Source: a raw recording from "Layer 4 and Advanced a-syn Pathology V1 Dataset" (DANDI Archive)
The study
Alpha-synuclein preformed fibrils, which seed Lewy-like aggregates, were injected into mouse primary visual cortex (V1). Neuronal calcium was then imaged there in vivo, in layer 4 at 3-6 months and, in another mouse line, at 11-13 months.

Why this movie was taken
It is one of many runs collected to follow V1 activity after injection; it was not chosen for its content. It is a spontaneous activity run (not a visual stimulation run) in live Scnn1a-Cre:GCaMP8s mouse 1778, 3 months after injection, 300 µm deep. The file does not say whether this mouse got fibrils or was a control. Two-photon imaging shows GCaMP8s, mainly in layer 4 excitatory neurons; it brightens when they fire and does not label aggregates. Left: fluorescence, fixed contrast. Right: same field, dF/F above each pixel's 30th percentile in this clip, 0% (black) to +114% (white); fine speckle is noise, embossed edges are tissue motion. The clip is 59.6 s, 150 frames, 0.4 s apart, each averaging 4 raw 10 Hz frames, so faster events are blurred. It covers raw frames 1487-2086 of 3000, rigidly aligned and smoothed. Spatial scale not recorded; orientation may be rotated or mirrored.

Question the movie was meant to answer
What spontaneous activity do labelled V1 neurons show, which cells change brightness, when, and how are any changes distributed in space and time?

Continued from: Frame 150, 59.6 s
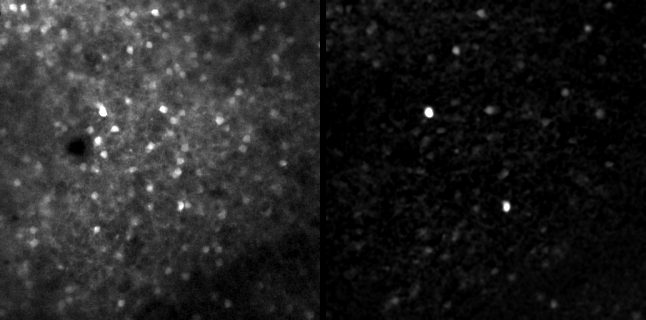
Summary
Layer 4 excitatory neurons receive thalamic and recurrent input; spiking admits calcium, which GCaMP8s reports until the calcium is cleared. Through most of the minute, a few scattered neurons fired on separate schedules over a dim network. A quiet start (0-2.4 s) gave way to isolated bursts, one at 4.0 s with signal in its proximal dendrites, and a long bout in an upper-left neuron (about 12-28 s). After near silence at 24.0 s, different neurons took turns until about 30.4 s. From about 33 s more cells were active at once.

Brief widespread rises crossed the neuropil throughout, too many and too graded for an exact count. The diffuse signal ran from about 25% below its median (2.0 s) to 19% above it (43.2 s), and sat about 10% higher in the second half. Some rises coincided with tissue blur, notably at 35.6 and 48.8 s, or with somata turning to dark spots at 33.6 s. Others came with sharp somata, so shared input or arousal is plausible; neuropil fluctuations in mouse V1 layer 2/3 are coherent over at least 200 µm (PMC5519560). The vessel lumen is too dark here to test this. Strong somatic activity often outlasted the rises: several neurons were bright at 44.0 s and 55.2 s, and two dominated at 59.6 s. No orderly wave or network-wide synchronous burst of somata appeared.

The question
The movie answers this partly. Spontaneous activity was sparse and staggered: compact somata brightened for about a second to many seconds, in changing, spatially scattered sets, with nearby cells no more alike in timing than distant ones. At 33.6 s a neighbouring pair stood out above and left of the vessel; at 44.0 and 55.2 s separate neurons were strong across the field; at 59.6 s two remained. Which strong somata changed, and roughly when, is clear to about 0.4 s. Whether the broad rises are neural is not, because movement contributes to several and there is no activity-independent label. Spike counts, connections and any effect of alpha-synuclein cannot be determined: treatment is unknown and aggregates are unlabelled.

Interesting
1. The strongest activity returned to the same cells. The neuron below the central group, bright from 38 s and at 44.0 s, sank to a low near 55 s and surged again by 58.8 s; the soma well right of the vessel, bright at 44.0 s, sank by 46-47 s and returned at 54.4-55.2 s. Neither became fully quiet in between. These may be preferentially excitable or co-driven cells. Position match is good; a stable ensemble is only a guess. Test: track cells over the full run and other days against shuffled activity.

2. The soma at the top of the central group, up and right of the vessel, had a modest bout at about 6-14 s, then stayed raised from about 38.4 s to the end, mostly at the display ceiling after 45.6 s. Repeated spiking is likely; poor calcium clearance is possible, though it dipped and recovered at 44.8-45.6 s. Confidence is moderate. Test: targeted recording with simultaneous imaging, then aggregate staining of the same cell.

3. Neuropil rises often fell within 0.4-0.8 s while strong somata persisted, suggesting brief shared input or arousal separate from local firing. In the dips at 2.0, 13.2 and 31.2 s the diffuse signal fell by about a fifth or more while steady somata kept nearly all their excess brightness, which argues against a simple illumination change there; several later rises lifted steady somata too. Confidence is low because of movement. Test: a static second-colour marker, pupil and running records, and thalamic axon imaging.

